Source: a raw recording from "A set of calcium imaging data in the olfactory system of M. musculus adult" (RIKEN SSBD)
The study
Two-photon GCaMP calcium imaging in living adult mice, from sensory neurons to mitral/tufted (M/T) cells, comparing activity during nasal airflow (natural breathing, artificial sniffing or continuous flow) and during odors at several dilutions.

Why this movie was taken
It is one of a series with two-odor mixtures under periodic or continuous airflow; it was not chosen for what it shows and may be uneventful. Olfactory bulb, M/T cells (dendrites in glomeruli, inferred); GCaMP variant not recorded. Odor, from the file label: amyl acetate + valeraldehyde 'AAval' 1:100000, proportions unknown. Airflow: one artificial sniff per 0.6 s (inferred). Stimulus times are not recorded; onset at about 48 s, the first of six presentations, is inferred from other trials of the series. Both panels show the same 509 x 24 µm strip, 0.66 µm per displayed pixel. Top, gray: fluorescence, fixed contrast, lightly smoothed. Bottom: dF/F against the mean of 41-46 s, 4 µm blur: black no change, red +30%, yellow +80%, white +150% or more, blue -25%, cyan -50%. 188 frames, 0.106 s apart, each the mean of 3 scans, cover 41.0-60.8 s of 315 s. No motion or bleaching correction, so tissue movement can mimic dF/F changes.

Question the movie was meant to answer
Does fluorescence in this strip change with the sniff cycle or around the inferred odor time, and if so where, when and in which direction?

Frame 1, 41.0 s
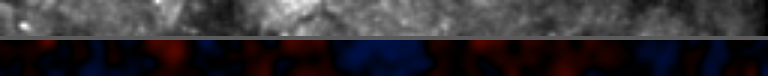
Mitral and tufted cells of the olfactory bulb relay what the nose detects to the cortex. Each sends its apical dendrite into a glomerulus, where it branches among the axon terminals of sensory neurons that all express one odorant receptor. Glutamate from those axons depolarizes the tuft, calcium enters, and GCaMP brightens, while periglomerular and granule cell inhibition can lower the signal. In other work sensory neurons also respond to airflow itself, partly mechanically, so M/T cells can follow each sniff without odor. Here a sniff every 0.6 s should supply that rhythm, and the amyl acetate-valeraldehyde mixture, expected near 48 s, tests whether odor adds to it, suppresses it or shifts its timing.

For now the tissue appears to be at its pre-odor baseline. The brightest, mottled stretch is probably dense dendritic neuropil of one or more glomeruli, and the dark gap beside it may be a vessel or sparsely labelled tissue between glomeruli. Calcium departs only weakly from the baseline mean: one broad patch next to the brightest neuropil sits slightly below it, and scattered smaller patches slightly above. These could be different sniff phases, spontaneous activity, noise or small tissue movements; a single frame, itself within the baseline window, cannot separate them.

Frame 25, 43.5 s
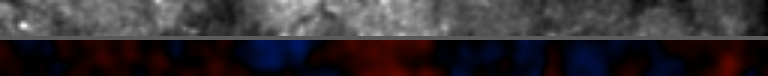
The M/T dendrites in one probable glomerulus cycle regularly before the inferred odor time. Calcium in the broad patch peaks near 41.1, 41.7, 42.4, 42.9 and 43.5 s, with troughs near 41.5, 42.1, 42.7 and 43.2 s, swinging about 10% either side of baseline, so its slight dip at the start was one phase of a repeated swing. The patch keeps similar borders and is roughly 60 µm wide, a plausible glomerular size.

If each sniff excites sensory axons and the tufts' calcium then falls, that would explain the swing. Its spacing matches the inferred 0.6 s sniff, without needing a slower spontaneous rhythm. The adjacent brightest neuropil behaves differently: it rises at 43.1-43.2 s while the patch sinks into a trough, then dips as the patch recovers. That could mean another sniff phase or independent activity, and argues against movement shared by the whole strip. Landmarks hold their positions, but small axial shifts remain possible.

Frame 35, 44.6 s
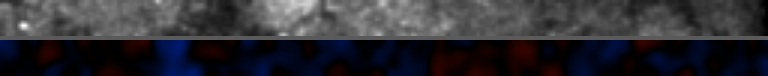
M/T dendrites in the broad patch are probably following the sniff cycle before any odor is expected. The patch lies above baseline at 43.5 s, below it at 43.8-43.9 s, above again at 44.1 s, near baseline by 44.3 s and below at 44.4 s. Highs and lows each recur after 0.5-0.6 s, which again fits the inferred sniff interval. Airflow-driven sensory input followed by calcium clearance, perhaps sharpened by inhibition, could produce this.

A smaller patch far beyond it dips at 43.9 s and rises with it at 44.1 s, so other glomeruli may share this phase. The brightest neuropil instead rises at 44.3-44.4 s, as the broad patch falls. This lag suggests a later sniff phase, but its cycle-to-cycle regularity is not yet shown. The patch's fall takes about 0.3 s, which a fast variant could follow (GCaMP6f decays in about 150 ms; PMC7378796), so it need not involve movement. Small axial shifts cannot be excluded, although landmarks hold and neighbors change oppositely.

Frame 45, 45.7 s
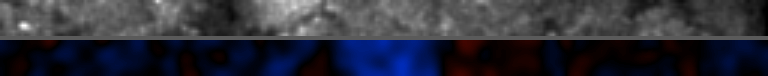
M/T dendrites in the broad patch keep cycling at the sniff interval, still before the inferred odor time. Their calcium peaks near 44.8 and 45.3 s and falls below baseline at 45.1 and 45.7 s, extending the 0.5-0.6 s spacing seen since 43.5 s. The 45.7 s trough is the deepest of this interval, but as one low in an ongoing swing it needs no odor suppression to explain it.

The adjoining neuropil on the far side of the sharp border is weakly raised at 44.6, 45.1 and 45.7 s, when the patch is near or below baseline, so separate glomeruli probably occupy different sniff phases. Airflow-sensitive input arriving with different delays, or inhibition, could produce this. One side of the brightest neuropil rises at 44.9 s, about 0.6 s after its earlier rise, supporting a lag, but its next peak is unclear.

The patch's fall from 44.8 to 45.0 s is again quick but within what a fast GCaMP variant could report. Axial movement cannot be excluded, though landmarks hold.

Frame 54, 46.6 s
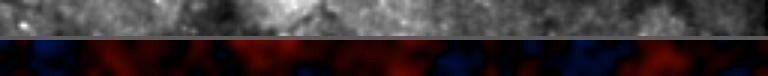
M/T dendrites in the broad patch complete another airflow-paced cycle, still before the inferred odor time. Their calcium jumps from the 45.7 s trough to a high at 45.9-46.0 s, sinks to a second trough at 46.3 s and is up again, more weakly, at 46.5 s. Because baseline averages over whole cycles, these troughs probably mark calcium clearing between sniffs, with or without inhibition, rather than activity driven below rest.

The brightest neuropil now shows a clearer lag. It stays low at 45.9 s while the patch is high, then peaks at 46.1 s and rises again by 46.6 s as the patch declines. With its rises at 44.4 and 44.9 s, this fits the sniff rhythm delayed by 0.1-0.2 s, perhaps because its sensory input arrives later or builds more slowly. The smaller distant patch is raised at 45.9-46.1 s and again at 46.6 s, probably in a similar rhythm.

The neuropil beyond the sharp border does not rise during the 46.3 s trough, which weakens my earlier suggestion that it runs in a steady opposite phase.

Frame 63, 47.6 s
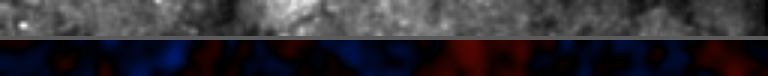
M/T dendrites in the broad patch are still paced by the sniff cycle, before the inferred odor time, but one of their peaks is much smaller. Their calcium falls to clear troughs at 46.9 and 47.5 s, continuing the 0.5-0.6 s series from 45.7 and 46.3 s. Between them, at 47.1 s, it recovers only to about baseline, where earlier cycles reached 5-14% above it. Airflow may have excited this glomerulus less on this sniff, or inhibition may be building. A small focus change could also explain it.

The brightest neuropil is high at 46.6-46.7 s, low at 46.9-47.1 s and high again at 47.2-47.5 s, strongest while the patch is in its trough. This supports its later sniff phase and argues against a uniform focus shift at that moment, although both regions dip at 46.9 s.

Beyond the sharp border, the neuropil rises weakly at 46.9 and 47.4 s and stays raised at 47.6 s, so an opposing phase, which I had downgraded, again seems possible but irregular.

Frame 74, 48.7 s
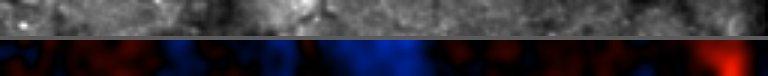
M/T dendrites in a region about 35 µm wide, just past the smaller distant patch, may be giving the first odor response. Their calcium is near or slightly below baseline at 48.5 s, then reaches about +30% in its core at 48.7 s, larger than this region's earlier fluctuations, and a thin process within it brightens, possibly a dendrite. Odor-driven sensory input could do this about 0.7 s after the inferred onset. A spontaneous burst, or local movement bringing the process into focus, remains possible until the rise persists or recurs.

The broad patch keeps following the sniff: it peaks at 47.8 and 48.3 s and dips at 48.0-48.1 and 48.7 s. Its strong peaks weaken my suggestion that airflow drive was waning, and the latest trough alone does not show odor suppression. The brightest neuropil is low at 48.2-48.3 s and peaks at 48.5 s, just after the patch, so its lag persists.

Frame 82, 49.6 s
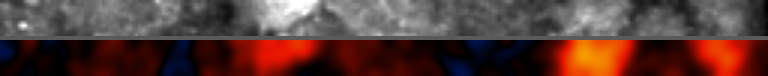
Odor-evoked excitation is now probably recruiting three glomeruli in sequence. M/T tufts in the first responder peak near 49.0 s, at about +70% in their core. Between it and the broad patch, a second region 40-50 µm wide starts at 48.8 s and reaches roughly +110% in its core by 49.1 s. The brightest neuropil, still near baseline at 48.8 s, joins at 49.0 s and reaches about +40% by 49.1-49.2 s. Neuropil across the dark gap rises only about 10% at 49.0 s, yet more than in earlier sniffs, so weak odor drive or one strong airflow volley may reach it. Differences in receptor affinity, odor arrival or local inhibition could set this order.

All three then decline, but the first responder and brightest neuropil rise again by 49.5-49.6 s, about one sniff later, so sniffing, or odor delivered in pulses, may be pacing the response. The second region rises only slightly again, perhaps because input persists or GCaMP's slow decay blurs cycles.

The broad patch keeps its rhythm, with an ordinary peak at 48.9 s, a trough at 49.3 s and recovery by 49.5-49.6 s, without clear odor excitation. This selectivity, with landmarks in place, makes shared movement an unlikely cause and a lone spontaneous burst at 48.7 s less likely.

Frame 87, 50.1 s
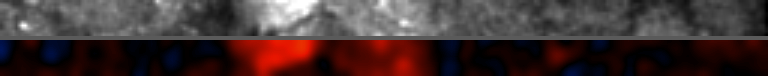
Odor-evoked excitation is now ending in two glomeruli while a third stays active. M/T tufts in the second region hold near +60% until 49.7 s, then fall to baseline by 50.1 s. The first responder fades from about +40% to near baseline by 50.0 s. Neither has risen again by 50.1 s, although the broad patch has begun its next upswing. Waning odor, receptor or synaptic adaptation, or growing inhibition could remove the drive; the odor's end is not recorded.

The second region's quick fall weakens my suggestion that slow GCaMP decay blurred its cycles, so continuing input more likely held it up earlier.

The brightest neuropil peaks again near 49.8 s and remains about +30% at 50.1 s, perhaps because its sensory input is stronger or longer-lasting. The broad patch reaches its trough at 49.8-49.9 s, about 0.6 s after the last, and is above baseline by 50.1 s. Airflow therefore probably still paces it, with no lasting odor suppression. These separate time courses argue against a shared focus shift.

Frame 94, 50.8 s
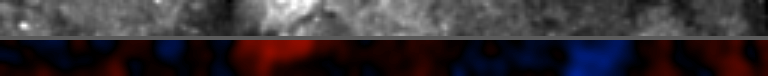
M/T tufts in the second odor responder have now swung from excitation to probable mild suppression. Their calcium, back at baseline at 50.1 s, falls below it from 50.2 s and stays roughly 5-8% down through 50.8 s, across the same territory that was excited. This outlasts a full sniff interval, unlike the broad patch's brief troughs. Adapted sensory input that no longer supplies airflow drive could cause it, as could afterhyperpolarization or periglomerular and granule cell inhibition. In other work, suppressed M/T calcium was nearly always matched by reduced glutamate input to the same glomerulus (PMC8059884), which favors less input. A local focus change is less likely because neighbors keep cycling.

The brightest neuropil fades to near baseline by 50.5-50.6 s, then recovers to about +10%, up to +20% in its core, by 50.8 s, so its response appears to be waning but still paced by airflow. The broad patch reaches a deep trough at 50.5 s and is above baseline again at 50.6-50.7 s, keeping its rhythm and earlier phase. The first responder rises only weakly at 50.7-50.8 s, too little to call renewed odor excitation.

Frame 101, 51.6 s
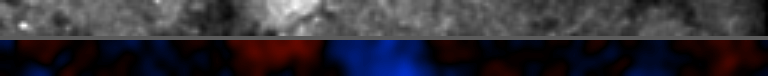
M/T tufts in the second odor responder remain mildly suppressed for about two sniff intervals before probably beginning to recover. Their calcium stays about 5-7% below baseline through 51.5 s, about 1.3 s after the dip began, then returns near baseline at 51.6 s. That single moment could still be a passing fluctuation. Fading inhibition or returning sensory input could explain it, and the duration makes one missed sniff an insufficient explanation.

The brightest neuropil keeps fluctuating while its level falls: it fades from about +10% at 50.8-51.0 s to near baseline at 51.4 s, then rebounds to about +15% at 51.5 s. The rebound is brief and already halved by 51.6 s, and the average over each sniff keeps sinking, so its response still appears to be waning. Lingering odor drive cannot be separated from airflow drive.

The broad patch has troughs at 51.1 and 51.6 s around a weak high at 51.4 s, so it holds its rhythm and still leads the brightest neuropil by about 0.1 s. The first responder stays only weakly raised, without a new odor-sized rise.

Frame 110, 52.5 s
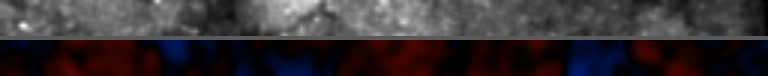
M/T tufts in the second odor responder are intermittently suppressed, so the return to baseline at 51.6 s was not a lasting recovery. Their calcium is about 5% below baseline again at 51.8-51.9 s, at baseline at 52.0-52.2 s, and slightly lower again by 52.3-52.5 s. Interrupted as it is, the low period has now lasted about 2.3 s, nearly four sniff intervals. Lasting inhibition or adapted sensory input could explain this. The returns to baseline may be airflow drive partly breaking through, and slow local focus drift remains possible.

The broad patch rises to a clear peak at 51.9-52.0 s, drops to a trough at 52.2 s and is above baseline by 52.5 s, so airflow probably still paces it. The brightest neuropil is low at 51.8-51.9 s, raised at 52.0-52.4 s and low again at 52.5 s, keeping its lag.

Neuropil between the broad patch and the second responder rises about 10% during the 52.2 s trough. This again suggests a different sniff phase there, and such opposite changes argue against shared movement.

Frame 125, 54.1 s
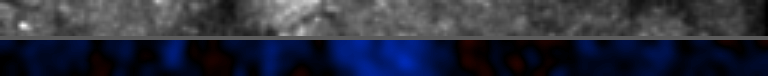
M/T tufts in the second odor responder remain slightly suppressed, now about 4 s after the dip began. Their calcium comes close to baseline at 52.9-53.1 s but is 5-8% lower again at 53.3 and 53.9-54.0 s. This outlasts their excitation several-fold, so a brief afterhyperpolarization alone is unlikely. Persistent inhibition or adapted sensory input is more plausible, though slow local focus drift or bleaching could add to so shallow a dip.

The brightest neuropil still follows airflow, with peaks of about +10% at 53.3 and 53.9 s, one sniff apart, and values below baseline at 53.6 and 54.1 s. The broad patch falls to troughs at 52.9, 53.5 and 54.1 s, each one sniff apart. Its peaks between them, at 53.1-53.2 and 53.7 s, reach only about 4-8% above baseline, so airflow may be exciting it slightly less than before.

Much of the strip is slightly low at 53.6 and 54.1 s, so a small shared focus change may contribute. It cannot explain the opposite changes at 53.9 s.

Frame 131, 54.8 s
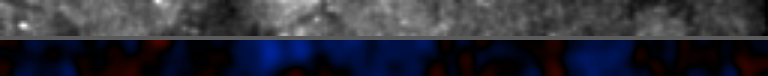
M/T dendrites here again follow the sniff, each glomerulus at its own phase. Calcium in the broad patch rises from its 54.1 s trough to about 5% above baseline at 54.2-54.4 s, returns to baseline at 54.5 s, reaches another trough at 54.7 s, about 14% down, and is recovering by 54.8 s. The swing is full-sized but sits a little lower than before the odor, perhaps through weaker airflow drive or slow drift. The brightest neuropil peaks at 54.5-54.6 s, as the patch falls, and dips by 54.8 s, consistent with later sensory input or slower build-up.

Neuropil across the dark gap rises weakly at 54.4-54.6 s, perhaps following airflow too. The rise also crosses the gap, so scattered fluorescence or slight focus change may contribute.

The second odor responder comes near baseline at 54.2-54.3 s but is slightly low again at 54.4-54.8 s, more than 4.5 s after its dip began. Lasting inhibition or adapted input, briefly offset by airflow drive, could explain this, though slow drift or bleaching remains possible.

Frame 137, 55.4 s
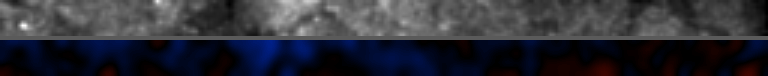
M/T tufts in the second odor responder may be coming out of their long suppression. Their calcium is clearly low at 54.8-54.9 s, shallower at 55.0 s, near baseline at 55.1-55.2 s and slightly above it at 55.3 s, about 5 s after the dip began. Fading inhibition or returning sensory drive could lift it. Because earlier returns were transient, the next sniffs must show whether this one lasts, but a rise above baseline argues against steady bleaching as the main cause.

The broad patch peaks at 54.9 s and reaches a deep trough at 55.2-55.3 s, about 0.6 s after its last. The brightest neuropil is lowest at 54.9 s and recovers at 55.1-55.2 s, keeping its lag but reaching only about baseline, so its extra drive may have faded.

Neuropil across the dark gap rises at 54.9-55.0 s while the brightest neuropil is low. This weakens scattered light from that neighbor as an explanation and supports its own airflow-driven input.

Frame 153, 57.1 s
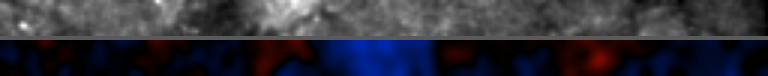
M/T tufts in the second odor responder have probably recovered from their long suppression. Their calcium now moves around baseline, with only shallow dips at 55.6-55.9 and 56.8 s, and a small part of the territory rises to about +15% at 57.1 s. Fading inhibition or renewed airflow-driven input could explain this. That focal rise is a single moment, so it is not yet a rebound or a new odor response.

A small bright structure at the edge of the dark gap brightens to about +25% at 56.2-56.4 s and fades by 56.6 s. This may be a brief burst in one dendrite or cell, although a slight shift of so sharp an edge could mimic it.

The broad patch still follows the sniff: it is high at 55.6, 56.1 and 56.8 s, and falls to troughs at 55.8, 56.5 and 57.1 s. Neuropil across the dark gap also rises at 56.2 and 56.8 s, so it may share this phase.

The brightest neuropil stays below baseline until 56.7 s, supporting the idea that its extra odor-period drive has faded. It then rises about 8% at 56.9-57.0 s, as the patch falls, so its later phase probably persists and a shared focus shift is unlikely.

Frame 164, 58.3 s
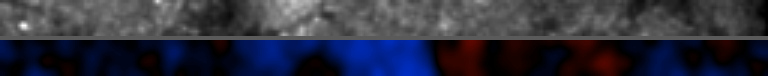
M/T dendrites are back to mainly sniff-paced activity about 10 s after the inferred odor onset. Calcium in the broad patch peaks at 57.3 and 57.9-58.0 s, between troughs at 57.1, 57.7 and 58.3 s, each one sniff apart. Neuropil across the dark gap rises and falls weakly with it, supporting a shared phase. Neuropil just past the patch's sharp border is slightly low at both peaks and raised by about 3% at 57.5 and 58.3 s, which strengthens the opposing phase I had called irregular. Later airflow input or inhibition could produce that offset.

The brightest neuropil peaks at 57.5 s, about 0.2 s after the patch. Both are low at 58.3 s, which a lag this short still allows.

The second odor responder stays near baseline, supporting recovery. A focal rise of about 10% returns at 58.3 s but is missing at 57.7 s, so it does not follow every sniff.

M/T tufts in the first responder rise to about +25% in their core at 57.4 s and fade by 58.0 s. Alone, this suggests a spontaneous or airflow-triggered burst rather than another odor response.

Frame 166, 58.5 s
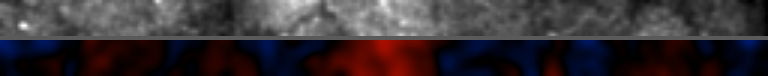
M/T dendrites in the broad patch begin another airflow-driven upswing. Their calcium climbs from about 15% below baseline at 58.3 s to nearly baseline at 58.4 s and about 12% above it at 58.5 s. Coming roughly 0.5-0.6 s after the last peak near 57.9-58.0 s, this fits the next sniff without needing new odor drive. A glutamate volley from sensory axons, with calcium entering faster than it is cleared, could produce so quick a rise.

Neighbors keep their own timing. Neuropil past the sharp border falls from above to slightly below baseline as the patch rises, supporting its opposing phase and arguing against a uniform focus shift. The brightest neuropil reaches its own low only at 58.4 s, just after the patch's, and nears baseline by 58.5 s, so its lag holds through this trough. Neuropil across the dark gap and the smaller distant patch rise weakly with the broad patch.

The second odor responder's focal rise is already gone at 58.4 s, so it was brief and not renewed odor excitation.

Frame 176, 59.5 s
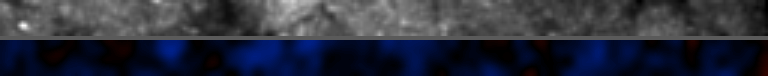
M/T dendrites remain paced by the sniff, without a new odor response. Calcium in the broad patch falls from its 58.5 s high to a trough at 58.9 s, climbs to about 15% above baseline at 59.1 s, as strongly as in any cycle so far, and is about 10% low again by 59.4 s. That fits another sniff volley followed by calcium clearance. The brightest neuropil and the neuropil past the sharp border rise at 58.7-58.8 s as the patch falls, supporting their later phases.

In the next cycle the brightest neuropil sinks to about 8% below baseline at 59.0 s and recovers only to about 2% below it at 59.2-59.3 s, just after the patch's peak. Its later phase may therefore persist on a lowered level. Most of the strip is slightly low at 59.5 s, including the second odor responder at about -6%; coinciding troughs or a small focus change could explain this.

The smaller distant patch rises about 9%, and up to 20% locally, at 58.7 s and fades by 59.0 s, while the first odor responder stays near baseline. This follows the broad patch's peak closely, so a strong airflow volley is a likelier cause than delayed odor drive.

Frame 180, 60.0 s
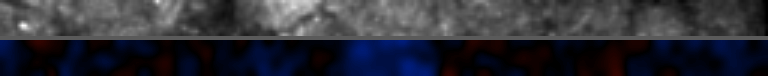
M/T dendrites in the broad patch answer the next sniff as regularly as before. Their calcium rises from slightly below baseline at 59.5 s to about +10% at 59.7 s, peaks slightly higher at 59.8 s, is only weakly raised at 59.9 s and lies about 7% below baseline by 60.0 s. A peak about 0.6 s after the one at 59.1 s fits one airflow volley per sniff. The fall is quick but within reach of a fast GCaMP variant.

The brightest neuropil is lowest at 59.7 s, as the patch rises, and only comes close to baseline at 59.9 s. Its lag is visible again, but its upswing stays weak. Neuropil across the dark gap and the smaller distant patch rise at about 59.8 s, probably with the same sniff. Neuropil past the sharp border is slightly low during the patch's peak and at baseline by 60.0 s, consistent with its opposing phase. These differences make the shared low at 59.5 s more likely coinciding troughs than lasting focus drift.

The second odor responder stays 5-6% below baseline until 59.8 s and returns to it by 60.0 s. Its level still fluctuates, so its recovery may be incomplete. No odor-sized rise appears.

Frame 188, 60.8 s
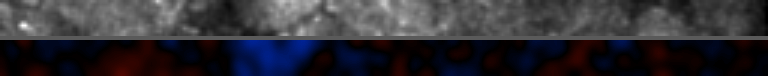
M/T dendrites end the sequence still driven by airflow, with no new coordinated odor response. Calcium in the broad patch sinks to a trough at 60.1 s, rises to about +8% at 60.3-60.4 s, is near baseline at 60.5 s, drops again to about 10% below it at 60.6-60.7 s and is recovering by 60.8 s. Peaks and troughs both recur after about 0.6 s, as expected for one sensory volley and one clearance phase per sniff.

The brightest neuropil never rises above baseline. It comes closest at 60.5 s, after the patch's peak, and is about 9% down at 60.8 s as the patch recovers. Its later phase may therefore persist on a lowered level, through inhibition, adapted input or local focus drift.

M/T tufts in the second odor responder go from about 5% low at 60.3-60.4 s to about 6% high, just over 10% at most, at 60.7 s, then fade. The first responder rises weakly at 60.4-60.5 s. These brief, staggered rises suggest airflow drive, spontaneous activity or noise, and leave the second responder fluctuating around baseline.

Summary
Sensory axons excite M/T tufts within glomeruli, raising their calcium and GCaMP signal, while local inhibition and calcium clearance lower it. A broad patch about 60 µm wide, probably one glomerulus, cycled every 0.60 s throughout, about 10% either side of baseline, matching the inferred sniff. The brightest neuropil cycled more weakly, on average 0.16 s later, and neuropil past the sharp border about half a cycle out of phase, by only 1-2%. Glomeruli therefore probably follow airflow at different phases.

Odor-like excitation appeared at 48.7 s in a first responder (core about +70%), at 48.8 s in a second (core about +110% by 49.1 s) and at 49.0 s in the brightest neuropil (core about +40%). It came in two pulses about 0.6 s apart, least clearly in the second, which with the first returned to baseline by about 50.1 s. The second then averaged about 4% below baseline until about 55 s. The brightest neuropil faded and sat slightly low from about 55 s, apart from brief rises. The broad patch kept its rhythm without a clear odor response. Brief later bursts were not coordinated like the first response.

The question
Yes for the sniff rhythm, probably for the odor. Fluorescence swings both ways at 0.60 s, most clearly in the broad patch: troughs at 57.1, 57.7 and 58.3 s surround peaks at 57.3 and 57.9-58.0 s. In companion trials of what appears to be the same field, the patch has this rhythm under periodic airflow but not under continuous airflow, so pulsed airflow probably drives it. Around the inferred odor time, three regions rise at 48.7-49.1 s, and the second responder then dips slightly for about 5 s. The first and second responders rise at about 49.1 s in all three companion trials; the brightest neuropil joins clearly in two and weakly in one.

Unrecorded sniff and odor times leave phase and latency relative to the stimulus unknown. No odor-free trial was compared, so the odor link is probable. Sniff-locked sideways movement is at most about 0.15 µm; axial movement was not measured, but opposite changes in neighbors argue against a uniform shift.

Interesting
1. The second responder's dip is shallow but outlasts its excitation several-fold, and a similar dip follows the response in the companion trials. This could be lasting periglomerular or granule cell inhibition, or adapted sensory input; elsewhere, M/T calcium suppression was nearly always matched by reduced glutamate input (PMC8059884). I am fairly sure of the dip and unsure of its cause. Imaging glutamate and M/T calcium together, with local GABA receptor block and motion correction, would separate these.

2. The broad patch cycles strongly yet shows no clear odor response, while both main responders follow the sniff weakly and still respond to odor under continuous airflow. Airflow drive and odor tuning may thus be separable. Its receptor may simply not bind these odorants at this dilution. Single odorants and higher concentrations would test this. The two odor pulses also occur under continuous airflow, so pulsed delivery, rather than sniffing, may cause them there.

3. Neighboring glomeruli hold different phases, and the brightest neuropil ends slightly low, on average about 4% at 58-61 s, as it does in the companion trials. Input delay, inhibition, bleaching or focus drift could contribute. I am fairly sure of the phase difference and less sure that the late fall is neural. Averaging over recorded sniff triggers, with a calcium-insensitive reference fluorophore, would test both.

